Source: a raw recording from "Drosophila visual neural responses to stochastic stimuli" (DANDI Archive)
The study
The authors image neurons of the motion-detection circuit in the optic lobe of living fruit flies during visual stimulation. They alter ion channel expression in single cell types to ask how the timing of inputs sets the speed tuning of motion detection. Mi1 is a medulla neuron that excites T4, the direction-selective cell for light edges.

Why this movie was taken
It is one of many recordings of Mi1, from control and manipulated flies, and was not chosen for what it shows. This female carries RNAi against a nicotinic acetylcholine receptor in Mi1. Mi1 expresses GCaMP6f (brighter when calcium rises), imaged by two-photon at 930 nm. One fluorescence panel, fixed contrast, no scale recorded. The excerpt is raw frames 4707-5486 of 11576, four averaged per movie frame: 195 frames, about 0.31 s apart, 0 to 59.69 s, if the stated 13 Hz is right (a series header says 3 Hz). Averaging hides faster changes. The stimulus during the clip is not stored. Stored frames appear already motion-corrected, which can leave black margins and jumps; bleaching is uncorrected. Horizontal stripes or uniform flicker are probably stray stimulus light. The picture may be rotated or mirrored.

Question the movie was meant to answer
How does calcium in Mi1 neurons with this manipulation behave over time while the fly views visual stimuli?

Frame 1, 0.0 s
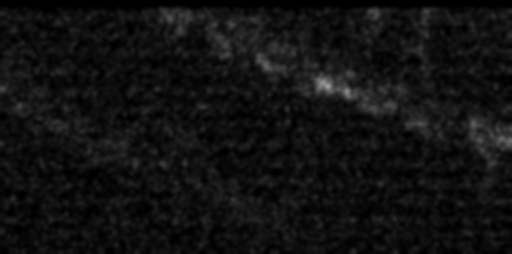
Mi1 neurons repeat once per column across the medulla, each serving roughly one point of the visual field. From other work, photoreceptors drive the lamina cell L1, which releases glutamate when light dims; Mi1 answers through inhibitory glutamate-gated chloride channels, so brightening relieves inhibition and depolarizes it. Mi1 arborizes mainly in layers M1, M5 and M9-10, and its acetylcholine excites T4 dendrites in M10, where its timing relative to other inputs shapes speed tuning. Mi1 also receives cholinergic input, probably including L5, so the nicotinic receptor knockdown here asks whether losing some of that excitation changes the size or time course of Mi1 calcium.

In this frame, Mi1 arbors form an oblique, broken band of varicosities, probably neighbouring columns within one medulla layer, with a much fainter second band that may be another layer of arbors. One or two varicosities stand out while most are barely above the background noise. They may hold more calcium, carry more GCaMP6f, or lie better in the focal plane; a single frame cannot separate these, nor distinguish rest from a response. Without the stimulus record or an untreated fly, the knockdown's effect cannot be judged from this clip.

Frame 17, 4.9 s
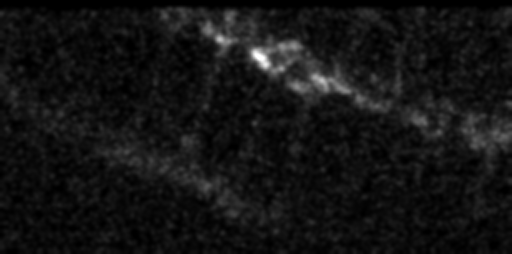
Calcium rises in many Mi1 columns from about 3.4 s, probably in answer to the visual stimulus. Through 2.8 s their varicosities only flicker, and the one that stood out at the start has dimmed by 0.9 s. Stray stimulus light then loses its steady stripes by 3.1 s, which suggests that the screen has begun to change. That first arbor brightens to about twice its earlier level by 3.7 s; the next one toward the upper end, called the lead arbor from here on, reaches more than twice its level by 4.6 s. The lead arbor's branch loop and the second band also about double, as expected if the whole cell depolarizes and the faint band is another arbor layer. The far-end arbor gains less.

The outer neurites keep their course through 4.6 s, so a change of focus explains this rise poorly. Depolarization by local brightening, through relief of glutamatergic inhibition, would fit. At 4.9 s a fine outer neurite changes position while the lead varicosity is brightest, so a shift of the section adds to that last step only.

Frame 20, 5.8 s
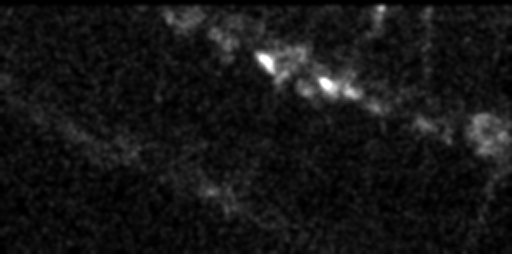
Mi1 calcium probably stays high through this interval, while a brief shift of the section hides part of it. From 4.9 to 5.5 s the outer neurites leave their usual course and the lead arbor and its neighbours soften, so their fading is probably not calcium clearance. At 5.8 s the neurites are back, and two varicosities in neighbouring arbors become the brightest, the far-end arbor resolves into a ring of terminals, and both bands strengthen. The lead loop and the second-band cluster nearest that column each gain about three quarters in this step, and the neighbouring arbor and the ring about 40 per cent.

Return of the section explains the reappearing neurites and sharper anatomy. Depolarization probably adds to it, because the gain reaches columns and layers together and follows by one step the brightest stray light so far, at 5.5 s. That order would fit an ON cell, though one such coincidence is weak evidence.

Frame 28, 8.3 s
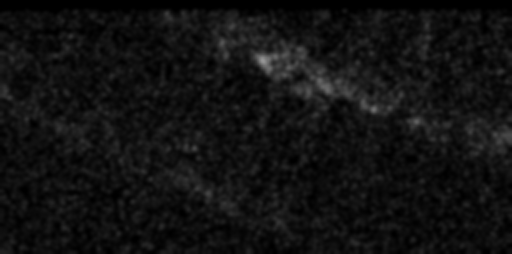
Mi1 calcium stays raised for most of this interval and then falls across columns. The lead varicosity is bright from 6.8 to 8.0 s, about three times its level at the start of the clip, and its neighbour peaks at 7.4 s. The second-band cluster nearest the lead column rises and dips with it and is also strongest at 7.4 s, so the two layers probably share one depolarization. The far-end ring fades earlier, from 6.8 s, so columns do not all follow the same time course.

At 8.3 s the lead varicosity, its loop and that second-band cluster drop by about half in one step, and the neighbour by about a third. The outer neurites keep their course and the lead arbor its outline, so a change of plane explains this poorly; the wider correction margin records a movement that alignment has already removed. GCaMP6f decay as the drive to several columns ends would fit. The rise therefore lasted about 5 s, from 3.4 s, which suggests a stimulus epoch of that length.

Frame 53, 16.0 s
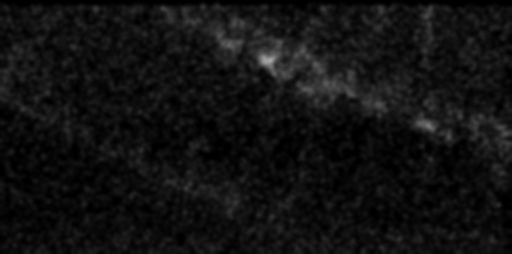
Mi1 calcium rests at a low level until about 13.2 s and then rises again in several columns, about 10 s after the previous rise. Stray light shows its steady stripes from 8.6 to 12.0 s, while every arbor is dim, and loses them before the new rise. The lead varicosity doubles by 13.8 s and an arbor near the upper end strengthens from 13.5 s. The column just beyond the lead one gains most: its third terminal, next to the lead arbor, is about four times brighter by 14.5 s, and its second-band cluster about three times. The repeat strongly suggests that the visual stimulus comes in epochs and drives Mi1. The far-end arbor does not join in.

This gain precedes the shift of the section that moves the outer neurites at 15.1 to 15.7 s. That shift helps to bring out an axon running from the third terminal to the second band, the evidence here that the bands are layers of the same cells. When the section returns at 16.0 s, the axon and this terminal fade together while the lead varicosity holds, so that fall is mainly movement.

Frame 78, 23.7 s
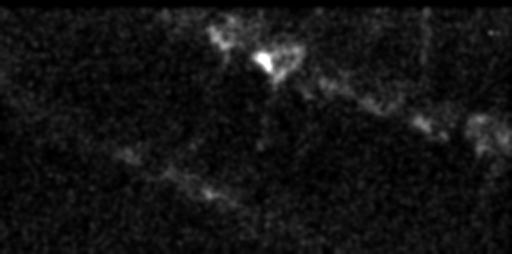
Mi1 calcium declines to rest and then rises steeply in one column, the lead one. After a brief brightening at 16.9 s, shared by the arbor two columns beyond and the second band, the lead varicosity fades to its low level by 19.7 s. The far-end ring brightens briefly on its own at 20.0 s.

At 23.4 s the lead varicosity more than triples within one step, and by 23.7 s it is four times its resting level. Its branch loop and the second-band cluster nearest it triple as well, and an axon appears below the loop. The column just beyond it does not change and the outer neurites keep their course, so this is probably depolarization of one whole Mi1 cell and not a change of plane. The rise comes 10 s after the one at 13.5 s and in the same step as a jump in stray light, so the stimulus probably triggers it.

The neighbouring arbor toward the upper end began to strengthen earlier, by 22.5 s, under the steady light, so spontaneous activity or another input must also contribute.

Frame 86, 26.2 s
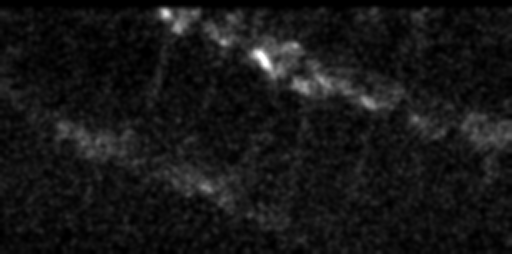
The lead Mi1 column holds raised calcium for at least 2 s after its onset. Its varicosity, branch loop and second-band cluster dip at 24.0 s, peak at 24.3 s, return at 25.2 s and weaken by 25.8 s together, while its axon stays visible and the outer neurites stay on course. Fluctuations shared by parts of one cell at fixed focus fit changing depolarization better than movement or a bright terminal merely held in the plane. Stray light is mostly low from 24.6 to 25.5 s, so the weakening could follow a darker stimulus, though this is a guess. Meanwhile the neighbour toward the upper end fades, so the columns do not change together.

At 26.2 s the section shifts: the lead loop loses its outline, the outer neurites fade and others appear between the bands. The upper-end arbor doubles in this step, and its second-band cluster and axon strengthen, so depolarization of that column may add to the shift. Neurites on both sides suggest that the main band is an intermediate layer, probably M5, with the second band perhaps M9-10.

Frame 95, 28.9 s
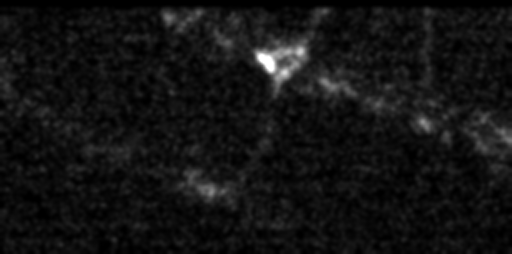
The lead Mi1 column stays strongly depolarized through this interval, and the upper-end column probably joins it briefly. At 26.5 and 26.8 s the upper-end arbor is more than three times its level before the shift, and an axon runs unbroken from it into a second-band cluster that has about doubled: the two bands are layers of the same cells. The section is displaced in just these steps, and the axon and much of the gain go when it returns at 27.1 s, so calcium and focus cannot be fully separated.

The lead varicosity and loop then stay bright to 28.9 s, with their axon below, an outer neurite above and the second-band cluster at the axon's end. This is Mi1's expected course through M1, M5 and M9-10. The cluster is about four times its level at 18.6 to 23 s, much as the varicosity is, so the whole cell is probably active. Neighbouring columns fade while it holds, and it outlasts the flicker of the stray light, which gives way to stripes from 28.3 s. Maintained excitation or slow calcium removal could sustain it.

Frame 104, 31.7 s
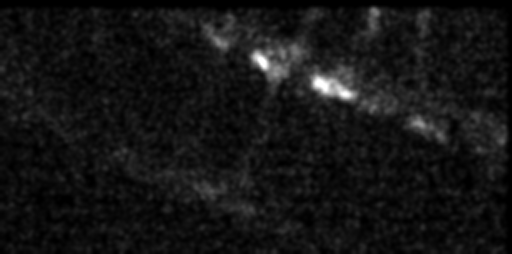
A single Mi1 column, the one just beyond the lead column, undergoes a calcium rise here. Its arbor stays weak through 30.2 s, strengthens by 30.8 s, and at 31.4 s two of its terminals are more than three times brighter than at the start of the interval. The outer neurite above it, probably this column's axon, gains about fivefold in parallel, as depolarization of the whole cell would predict. The lead arbor keeps its outline and the outer neurites their course, so a depth shift fits poorly. Stray light shows steady stripes throughout, so this rise does not start with a flicker epoch; spontaneous activity, or something in the steady scene, could drive it.

The lead column stays high from 29.2 to 31.4 s without flicker, in its varicosity, loop, axon and second-band cluster. GCaMP in a stable plane alone would not explain that, since the same parts were dim, at the same focus, before 23.4 s. At 31.7 s its varicosity, loop and cluster weaken together while the neighbour stays bright, so its calcium is probably starting to fall.

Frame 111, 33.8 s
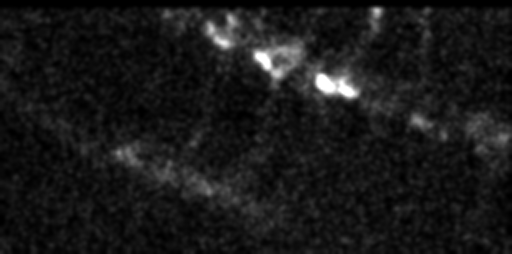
The Mi1 column just beyond the lead one keeps its calcium high for the whole interval, and from 33.2 s several other columns join it. Its two terminals stay near the limit of the display from 32.3 s, and its outer neurite is also strong, with a dip at 32.9 s that the terminals share. A single brief GCaMP6f transient should have faded within these two seconds, so the elevation is sustained or repeated.

The lead column falls meanwhile: by 33.2 s its varicosity is less than half its level at 31.7 s, and its loop and second-band cluster are lower too, with the outer neurites on course. This is probably calcium removal after the long plateau.

Then the lead varicosity more than doubles by 33.8 s, its loop and second-band cluster with it, and the arbor next to it toward the upper end strengthens along with its axon and second-band cluster. Stray light loses its stripes at about the same time, 10 s after the 23.4 s rise. Depolarization of these columns by a new stimulus epoch fits best. The farther arbors change much less.

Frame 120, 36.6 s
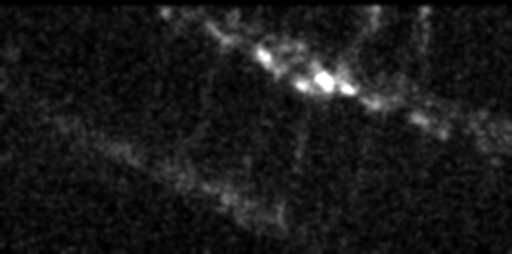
Mi1 activity is at its broadest here: at 34.2 s the lead column, the one beyond it, the one toward the upper end and much of the second band are bright together, probably driven by the stimulus epoch that began near 33.3 s. At 34.5 to 34.8 s the section shifts: outer neurites leave their course, axons appear below the upper-end arbors, and the two bright terminals of the column just beyond the lead one dim while a third terminal and an axon below it emerge. They are bright again by 35.1 s, so that dip is not calcium loss.

From 35.7 to 36.6 s the lead and upper arbors weaken and most of the second band with them, while the column just beyond the lead one stays near the limit of the display. Its own second-band cluster instead gains strength, reaching about one and a half times its level at 34.2 s, and its third terminal is brighter than at 34.8 s, so its calcium is probably still raised or rising as the others decline. The axon reappears at 36.6 s, so the section has begun to move again and contributes to the third terminal.

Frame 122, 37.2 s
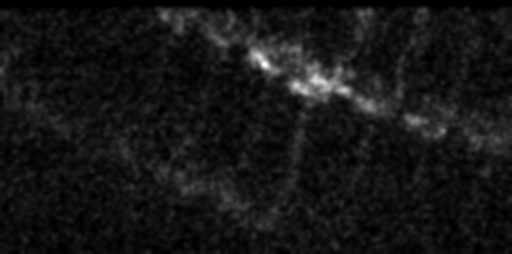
The Mi1 column just beyond the lead one slides through the focal plane here, and its calcium may also be falling. Its main terminal, the brightest at 36.6 s, shrinks by 36.9 s and by 37.2 s has faded into a finer tangle of branches. GCaMP6f could decay that fast, but the axon below this arbor strengthens at 36.9 s and by 37.2 s can be followed almost to the second band. A calcium fall throughout the cell would not make its axon easier to see, so the section now probably runs along the axon and past the thickest terminals. The continuous course supports the two bands being layers of one column.

The second band fades and breaks up, an upper-end axon appears only at 36.9 s, and an outer neurite farther along becomes traceable, all fitting movement. Because axon visibility and terminal brightness separate here, the axon was a poor guide to matching planes at 36.6 s, and that calcium rise is less certain.

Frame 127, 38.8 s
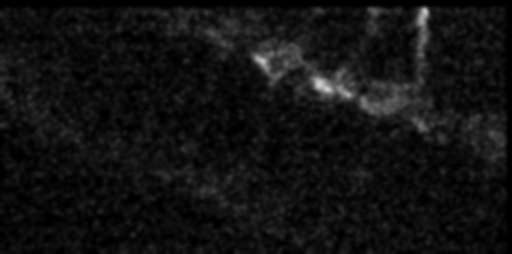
Mi1 calcium falls across several columns here, probably because the stimulus epoch that began near 33.3 s has ended. The lead varicosity peaks at 37.8 s and is down by half at 38.8 s; its branch loop falls nearly as much and its second-band cluster by about half, while the column just beyond it loses about a third. Stray light recovers its stripes at 38.5 s. The loop stays recognizable and is finely drawn at 38.8 s, so loss of focus does not explain the fall, and the time course is slow enough for GCaMP6f.

The neighbouring column's two main terminals return at 37.5 s as its axon fades, supporting the view that they had slipped out of plane at 37.2 s.

One column goes the other way. The outer neurite farther along more than triples from 37.5 to 38.8 s, and the arbor it reaches, now a cup of branches, more than doubles. Part of the early gain is the section returning, but from 37.8 s neurite and arbor rise together on an unchanged course, so this Mi1 cell is probably depolarizing while the others recover.

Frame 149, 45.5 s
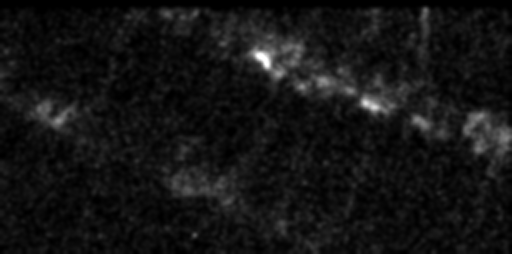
One Mi1 column stays active after its neighbours quieten, and then a new rise spreads over several columns. The outer neurite that strengthened by 38.8 s doubles again by 39.4 s and its cup-shaped arbor brightens with it; both then decline over about 4 s on an unchanged course. This looks like prolonged depolarization of a single cell under steady stray light. The lead varicosity is briefly bright at 39.7 to 40.0 s, but most of the main band is dim from 40.3 to 42.8 s. With anatomy in place, that is probably resting calcium.

From 43.7 s, 10 s after the previous rise and as stray light loses its stripes again, the far-end arbor strengthens first, doubling by 44.0 s. The lead varicosity doubles in one step at 44.6 s, as does the arbor two columns beyond, and both are very bright at 45.5 s; the column between them changes less. The second-band cluster of the lead column rises with it. Another cluster brightens in the second band near the upper end, probably belonging to a column whose main arbor is out of view. A stimulus epoch driving columns at different times would fit.

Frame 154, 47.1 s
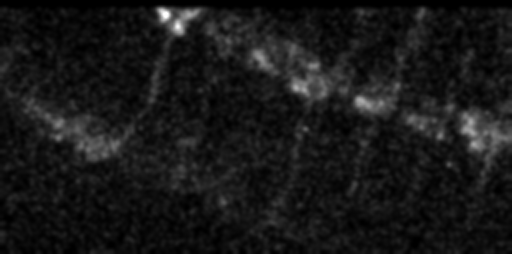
The upper-end Mi1 column undergoes a calcium rise here, and the section shifts only afterward. Before that, the lead varicosity dims from 45.5 to 46.2 s with its loop recognizable, which fits calcium decaying from its peak.

At 46.5 s the upper-end arbor is already nearly twice as bright, its axon appears, and its second-band cluster doubles. By 46.8 s arbor and cluster are each about four times their earlier level, while the outer neurites elsewhere still keep their usual course. Terminals, axon and deeper cluster rising together, by the same proportion, are what depolarization of one whole cell predicts. The axon can be followed between the bands, as it could at 26.8 s.

At 47.1 s the plane does move: the outer neurites leave their course, and axons appear below the column just beyond the lead one and the next along. Those axons come into view more plausibly by movement than by simultaneous activity. The upper-end arbor and cluster hardly change in that step, so the shift adds little to their rise.

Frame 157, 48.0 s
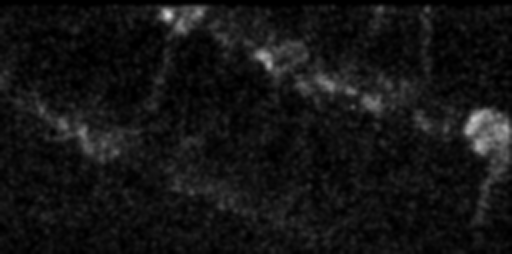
The far-end Mi1 column probably undergoes a calcium rise at 48.0 s, while the upper-end column begins to recover. The far-end arbor was already raised before this interval; it softens into a diffuse patch at 47.4 s, resolves into a ring of terminals at 47.7 s, and is about one and a half times brighter at 48.0 s in roughly the same outline. The axon below it doubles in the same step, as depolarization of the whole cell would predict. That axon has been in and out of view, so better focus may add to the gain.

The section returns meanwhile: the axon below the column just beyond the lead one is gone by 47.4 s, the next column's by 47.7 s, and the outer neurites are back on course by 47.7 s. The upper-end arbor, its axon and its second-band cluster nevertheless stay bright at 47.7 s, and they weaken together by 48.0 s, which supports calcium in that cell and argues against a mere change of plane. The lead varicosity is bright at 47.4 to 47.7 s and falls by about a third at 48.0 s, so columns do not change together.

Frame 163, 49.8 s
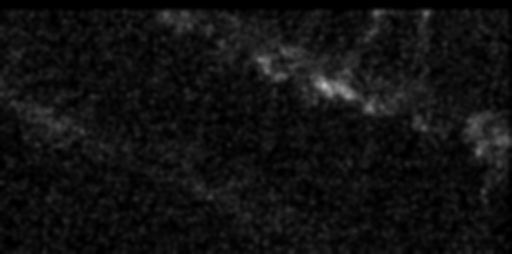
Calcium falls in the far-end and upper-end Mi1 columns together, as the stray light recovers its stripes from 48.3 to 48.6 s and the stimulus epoch probably ends. The far-end ring separates into bright terminals at 48.3 s, then dims quickly by 48.9 s and more slowly to 49.8 s, while remaining recognizable as the same ring. The upper-end arbor loses about half its brightness by 48.9 s, and its axon and second-band cluster decline over the same steps. The outer neurites keep their course, so GCaMP6f decay after depolarization explains both columns better than movement. The axon below the ring partly returns at 49.5 s without its terminals, so a little movement remains.

The column just beyond the lead one then rises alone: one of its terminals and its outer neurite strengthen at 49.5 s, and its main terminal gains nearly half by 49.8 s as the lead varicosity dims, its loop still outlined. Because terminals and neurite rise together under steady stray light, this is probably depolarization of that one cell, spontaneous or driven by something in the steady scene; a small plane change may contribute.

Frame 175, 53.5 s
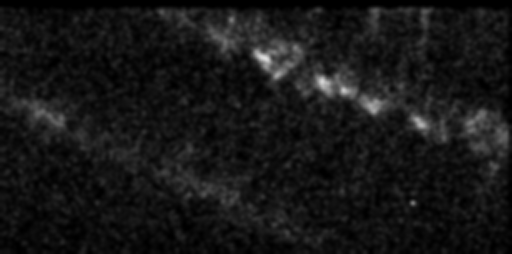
Several neighbouring Mi1 columns share a calcium rise at the end of this interval, about 10 s after the rise near 43.7 s and as stray light loses its stripes once more. By 53.5 s terminals of the column just beyond the lead one and of the next two along brighten together, by about a third to twofold, and the second band strengthens in several places. Meanwhile the lead loop keeps nearly its 52.9 s outline, the outer neurites do not sharpen, and no axons appear between the bands, so this is not like the earlier plane shifts. Depolarization across layers by a new stimulus epoch fits best. The lead varicosity and the far-end ring change little.

Before that, stray light is steady and most columns are low. The lead varicosity and its neighbour brighten together for one step at 51.7 s and drop back at 52.0 s. So brief and shared a change could be a small movement or a short burst of input. The lead varicosity then recovers and stays moderately raised, with its loop clear, while the neighbour declines again by 53.2 s.

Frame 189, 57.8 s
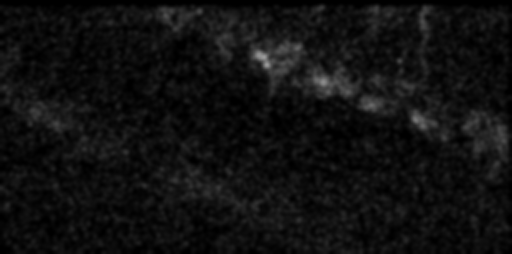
Mi1 calcium stays raised in several columns and then falls, with a late peak in the lead one. The columns beyond the lead one, and two stretches of the second band, remain bright to 54.5 s with the outer neurites on course, so the shared rise at 53.5 s lasts about a second. From 55.1 to 55.7 s the section shifts and these columns look weaker, partly through movement.

The lead varicosity becomes very bright by 56.3 s. Its branch loop and its second-band cluster reach well above their 55.7 s levels with it, and a faint axon appears below the loop. Return of the section contributes, since outer neurites sharpen at the same time, but the neighbouring columns regain no more than their 53.5 s level, so the extra gain is confined to this cell.

By 57.8 s the varicosity, loop and cluster have each fallen by more than half, and other columns have dimmed too, while the outer neurites stay in place. GCaMP6f decay fits this better than defocus. The fall comes about 4 to 5 s after the rise at 53.5 s, as in earlier epochs.

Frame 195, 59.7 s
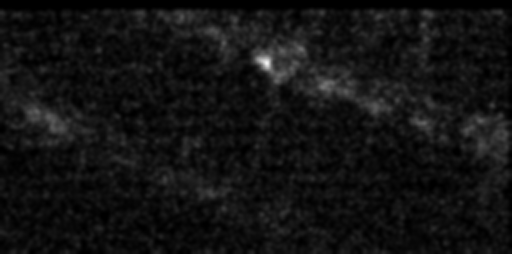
The lead Mi1 column probably undergoes a small calcium rise of its own at the end of the clip, after the stimulus epoch. Stray light has recovered its stripes by 58.8 s. The lead varicosity, low from 58.2 to 58.8 s, gains about half in one step at 59.1 s and stays bright to 59.7 s. Its branch loop gains about a fifth, its own second-band cluster nearly doubles in the same step and remains partly raised, and the axon between them strengthens by 59.7 s. Parts of one cell rising together favour depolarization, although the change is small. The column just beyond it weakens over the same steps and the outer neurites hold their course, so general refocusing is a poor explanation. With steady light, spontaneous activity or a local feature of the scene could drive it.

A different cluster in the second band, near the upper end and far from the lead column, brightens from 59.4 to 59.7 s; it probably belongs to a column whose main arbor is out of view. The far-end ring brightens to 59.4 s, with a neurite below it, and then fades, so several columns still change independently.

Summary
Mi1 neurons, one per column, carry brightening signals to T4. From other work, light relieves inhibition from L1, and the resulting depolarization raises calcium. Here Mi1 arbors form two bands, probably M5 and perhaps M9-10; at 26.8 and 46.8 s an axon can be followed between them, so they are layers of the same cells.

Calcium changed on two scales. First, most columns and both bands brightened in epochs of about 5 s that recurred every 10 s, starting near 3.4, 13.5, 23.4, 33.4, 43.7 and 53.5 s. In these epochs stray stimulus light flickered and lost its steady stripes. Second, single columns stayed bright for seconds, partly outside the epochs: the lead column from 23.4 to about 31.5 s, its neighbour from 31 to 38 s, and the next column's outer neurite from 38.5 to about 42 s. The upper-end column was high at 46.8 to 48.3 s and the far-end column peaked at 48.0 s.

The section shifted briefly near 5, 15, 26.5, 34.6, 37, 47.1 and 55.5 s, bringing axons into view; changes confined to those moments are less certain.

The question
The movie largely answers this. Although the stimulus was not stored, its stray light probably marks its timing, and Mi1 calcium in this knockdown fly follows it. Averaged over all measured arbors, fluorescence is about 1.5 times higher in the epochs than between them, and the difference remains when displaced frames are left out. Within epochs, Mi1 brightness tends to follow brighter stray light by about 0.3 s, as expected of an ON cell (weak correlation, 0.35, not reproduced when epochs are mismatched). The best single-cell evidence is the lead column, whose varicosity, loop and second-band cluster rise three- to fourfold together at 23.4 s and stay high while neighbours do not.

The knockdown therefore does not abolish stimulus-locked calcium. Two control recordings also show a cycle near 10 s, but their stimuli and planes may differ, so neither response size nor timing can be compared. Averaging to 0.31 s hides the timing relevant to speed tuning.

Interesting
1. Elevations of about 4 to 8 s appear in the lead column, then its neighbour, then the next along, at 23.4, 31 and 38.5 s, two of them starting under steady light. Slow drive from the network, a slow feature of the scene or spontaneous activity could cause this. High confidence that they differ between columns, low on the cause or on a travelling order. Recording in darkness, with the stimulus log, in control and knockdown flies would separate these.

2. Parts of one column change together. After removing what all columns share, the lead varicosity still follows its own second-band cluster closely (correlation 0.79), and the upper-end arbor follows its own (0.78). Depolarization therefore probably spreads through the whole cell, so M5 could report what reaches the deeper layers. Moderate confidence, because focus also couples parts. Two-layer imaging with a calcium-insensitive red marker would test it.

3. Columns respond to the same epochs unequally: the far-end ring gains little in some and doubles in others. They may see different points of a patterned stimulus. Moderate confidence that they differ, low on the cause. Mapping receptive fields would test it.

